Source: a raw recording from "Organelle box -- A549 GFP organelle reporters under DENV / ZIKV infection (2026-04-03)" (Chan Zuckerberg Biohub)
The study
Live A549 human lung adenocarcinoma cells, each well carrying one GFP-tagged organelle marker, were imaged in 3D every 6 hours on an Andor Dragonfly spinning-disk confocal. Conditions were dengue virus, Zika virus, or no virus (two uninfected replicate wells). The collection allows organelles to be compared across these conditions over time.

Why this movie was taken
It is one of 14 uninfected control fields for this marker, from well A5; no virus was added. Left panel: GFP-tagged GOLGA2, a Golgi apparatus marker, as the archive's maximum projection, which may not span the full cell depth; gamma 0.7, and the brightest parts can saturate. Right panel: label-free phase of the same field, one plane. The archive's machine-predicted nucleus and membrane channels are not shown. Scale 0.352 µm per pixel. Only 4 frames, at 0, 6, 12 and 18 h after the first frame, so cells may move, divide or detach unseen between frames. Contrast is fixed; bleaching, drift and focus are uncorrected. Fields of one well may overlap and are not independent replicates.

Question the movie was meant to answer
Without virus, what do the GOLGA2 signal and the cells look like over 18 h, and does anything change, as a baseline for the infected wells?

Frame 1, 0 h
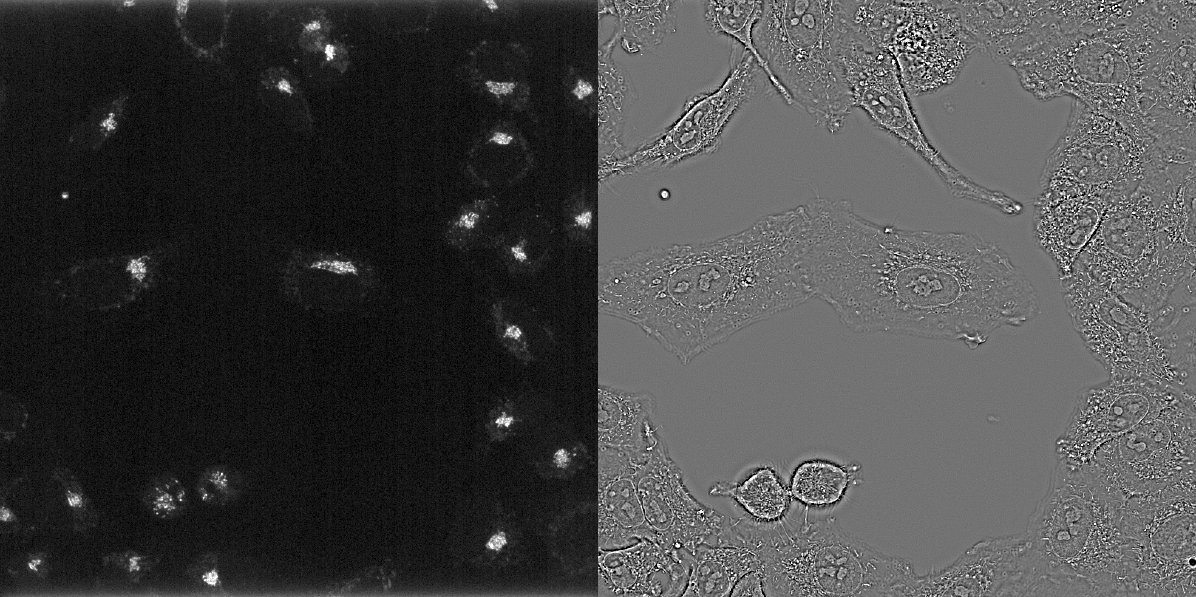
These A549 lung epithelial cells each carry a Golgi ribbon, cisternal stacks linked side by side and normally gathered near the centrosome by dynein moving along microtubules. GOLGA2 (GM130) is a golgin on the cis face. In other work it tethers vesicles arriving from the ER through p115 and helps keep stacks linked, so the tag reports where the cis-Golgi lies and how intact it is. Dengue and Zika replicate on ER membranes and send virions out through the Golgi, so these virus-free cells set the baseline for any Golgi remodelling.

Most cells now have an interphase Golgi: one compact, mottled GOLGA2 cluster beside the nucleus. In one well-spread cell within the gap, the ribbon stretches as a crescent along the nuclear edge. Weak surrounding signal may be small carriers, unbound protein or autofluorescence.

The culture is subconfluent, with spread and elongated cells bordering open substrate. Two touching, rounded cells at the lower edge of the gap hold GOLGA2 in scattered puncta rather than one compact mass. They are probably daughters finishing division, because mitotic CDK1 phosphorylation disperses the Golgi and it reassembles afterward, but rounding alone could also make it look scattered.

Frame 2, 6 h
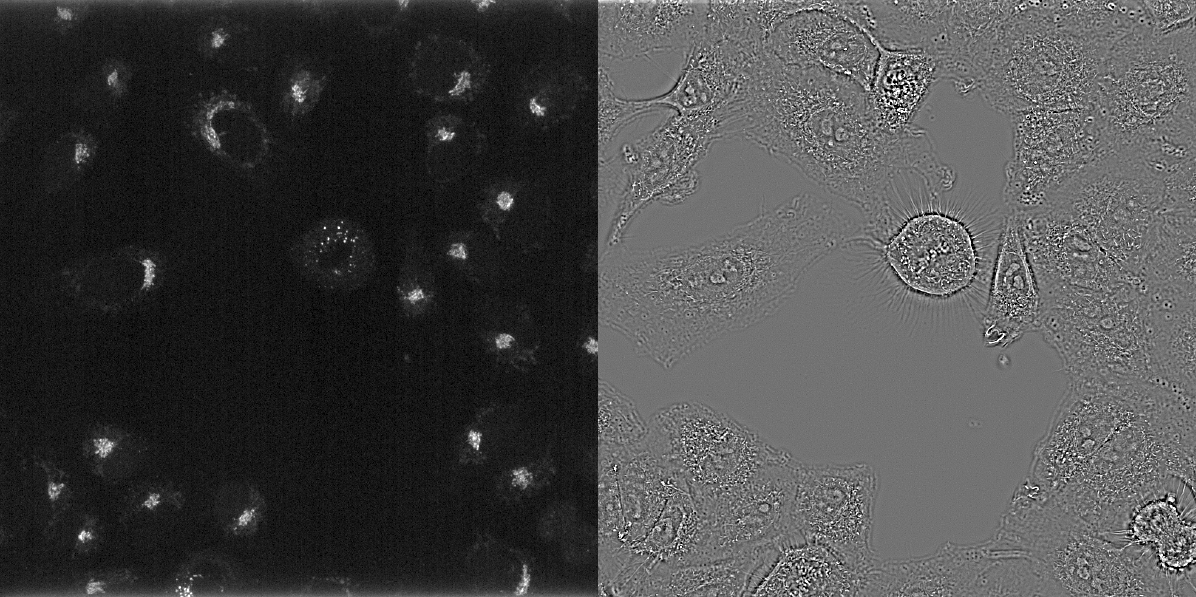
The spread cell in the gap has probably entered mitosis and taken its Golgi apart. At about its former position is a large, rounded cell held by radiating retraction fibres. A dense bar across its middle fits chromosomes at a metaphase plate, and GOLGA2 is excluded there, lying instead in separate puncta and a faint cytoplasmic haze. In other work, CDK1 phosphorylates GM130 at Ser25 and p115 lets go; whether the phosphate acts directly or by favouring importin-α, which competes with p115, is debated [PMC6754406]. GRASP phosphorylation unlinks the ribbon [PMC9263219]. The still-flat neighbour keeps a compact ribbon, so dispersal is not field-wide. A domed cell cut by the lower border also has some GOLGA2 puncta.

Where the rounded pair sat, flat cells now carry compact juxtanuclear clusters. This supports daughters rebuilding their Golgi, though identity across 6 h is uncertain. Cells have also moved into the upper gap, and one there has a looser ribbon curving around its nucleus. Near the lower right, a two-lobed, rounded cell with retraction fibres shows only faint, diffuse signal. The flat cell there at 0 h already had just a dim perinuclear rim, so this does not show Golgi loss; it could be dividing or dying.

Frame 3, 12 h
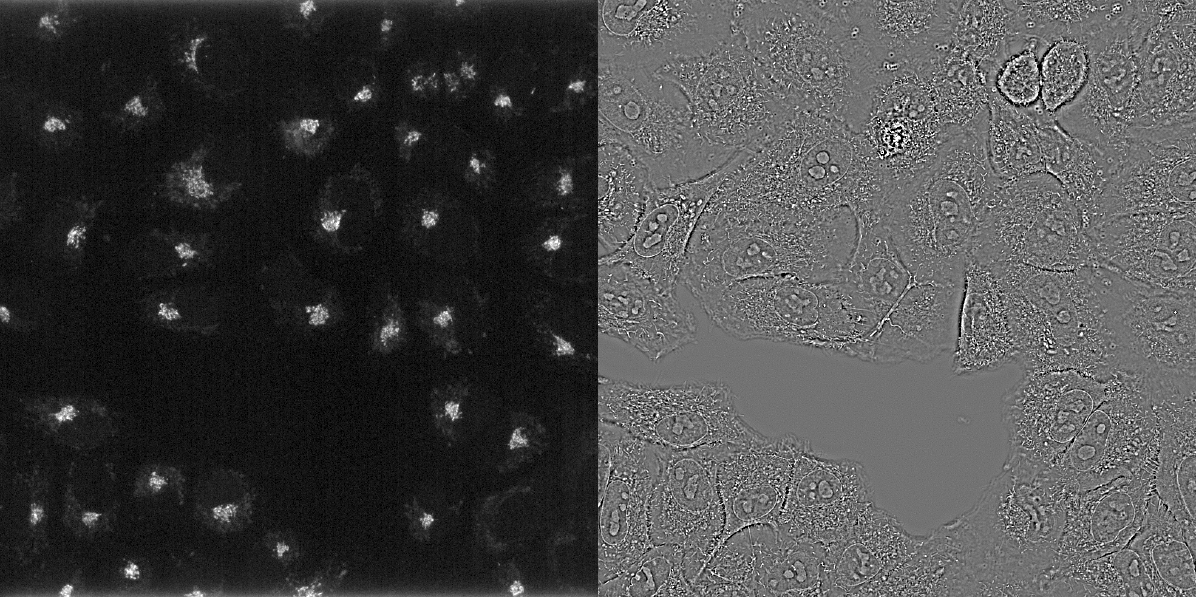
The mitotic cell has left its rounded state, and its Golgi has probably reassembled in its daughters. Where it stood, flat cells now each hold a compact, mottled GOLGA2 cluster, with no field of scattered puncta. Dephosphorylation of GM130 and the GRASPs at mitotic exit, followed by dynein-driven gathering, would do this well within 6 h, but no daughter can be traced with certainty.

Mitotic dispersal recurs as cells cycle: two rounded, touching cells in the upper right hold GOLGA2 in several small clusters, fitting new daughters whose Golgi has partly coalesced.

Cells have advanced into the gap, roughly halving the open substrate from about 20% to 9% of the field. Cells with bright GOLGA2 rise from about 21 to 35, more than division alone is likely to give in 6 h, so immigration probably contributes. Clusters along the free edge do not all lie on the gap-facing side of the nucleus, so this migration shows no uniform Golgi polarity. The two-lobed cell is gone; flat cells there carry only faint GOLGA2, one as a crescent around its nucleus, which fits division of a weakly labelled cell rather than death, though lineage is unproven. Elsewhere interphase Golgi remains mostly compact.

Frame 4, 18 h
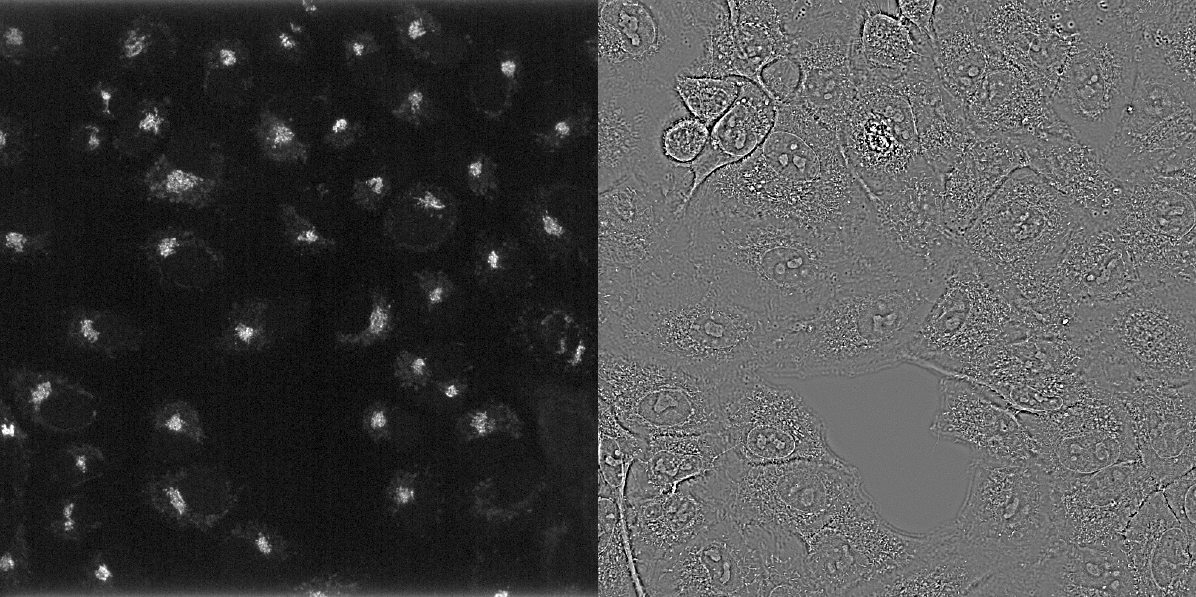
The epithelium keeps closing its gap while interphase Golgi stays mostly assembled. Cells have spread inward from several sides, cutting open substrate from about 9% to 4% of the field, and the bordering cells carry juxtanuclear GOLGA2 clusters. A large cell in the upper left keeps its broad, mottled Golgi in nearly the same place, showing that ribbon size can persist between frames.

The rounded pair seen at 12 h is gone; flat cells with compact clusters now occupy that area, consistent with daughters respreading and regathering their Golgi, though lineage is unresolved. A new group of rounded or contracted cells in the upper left holds small, discrete clusters, perhaps recent daughters or cells crowding over neighbours.

At the right, one flat cell has Golgi fragments strung around its nucleus. The nuclear region is coarsely mottled without clear nucleoli, which could be condensing chromatin. This may therefore be ribbon unlinking in G2 or prophase, a step required for mitotic entry in other work [PMC9263219], or stress or normal variation. In the lower right, faint crescents without a compact cluster remain, so weakly labelled cells are part of the baseline. Thus, scattered or faint Golgi in a single cell is not evidence of infection.

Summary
In these uninfected A549 cells, GOLGA2 (GM130) marks a cis-Golgi that mostly stays compact beside the nucleus in interphase. In other work, GM130 tethers ER-derived vesicles, ribbon links join the stacks, and dynein gathers them near the centrosome; none of these is tested here. At 0 h most cells have one mottled cluster, while a rounded pair holds scattered puncta. At 6 h the pair's area is occupied by flat cells with compact Golgi. A spread cell in the gap has probably become the large rounded cell whose GOLGA2 lies in puncta and haze around a plate-like bar, fitting mitotic disassembly driven by CDK1. By 12 h flat cells with compact clusters occupy that site, and another rounded pair holds several small clusters. By 18 h that pair too is gone, and one flat cell carries fragments around its nucleus. A few lower-right cells show only faint rims or crescents at 0, 12 and 18 h. Open substrate falls from about 31% of the field to 20, 9 and 4%, fastest over the first 12 h, probably through migration, spreading and division.

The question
The movie answers this partly. All four frames show the baseline: mostly compact, juxtanuclear GOLGA2, with no field-wide fragmentation. Median cluster brightness falls by about 20%, mostly by 6 h; bleaching, focus or biology could cause this, and saturation at 0 h may hide part of it. What changes most is the culture, from about 20 to 38 cells with bright GOLGA2 away from the borders. Dispersed Golgi occurs mainly in rounded, probably dividing cells (0, 6 and 12 h), with a fragmented flat cell at 18 h and weakly labelled flat cells besides. Infected wells should therefore be compared by the fraction of cells affected, matched for cell-cycle state, density and label strength. One field at 6 h intervals cannot give division rates, follow most lineages, or show variation between wells. It also contains no virus comparison.

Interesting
1. A large cell with prominent nucleoli may tighten its Golgi without a seen division. GOLGA2 forms a loose ring or curve around a nucleus at 0 and 6 h, then a broad cluster at 12 and 18 h. Crowding or cell-cycle progress could cause this. Identity is only moderately likely: at 12 h an adjacent cell has an arc-shaped Golgi too, and the granular neighbour borders both. Imaging every 10 min with a cell-cycle reporter and controlled density would test it.

2. That granule-packed neighbour probably persists through all four frames with a compact GOLGA2 cluster nearby. The granules could be lysosomes, lipid droplets or lamellar bodies, since A549 cells resemble type II alveolar cells, or signs of stress. Persistence is likely; content is unknown. LysoTracker, a lipid dye, ABCA3 staining and a viability dye would separate these.

3. At 6 h, the rounded cell keeps discrete GOLGA2 puncta, suggesting that Golgi matrix remnants persist rather than dissolve fully. In other work, mitotic clusters of matrix proteins form a pool separate from Golgi enzymes [PMC9263219], so the puncta do not show where the enzymes are. Confidence is moderate, from one cell. Co-imaging chromosomes, an ER marker and a Golgi enzyme would test it.

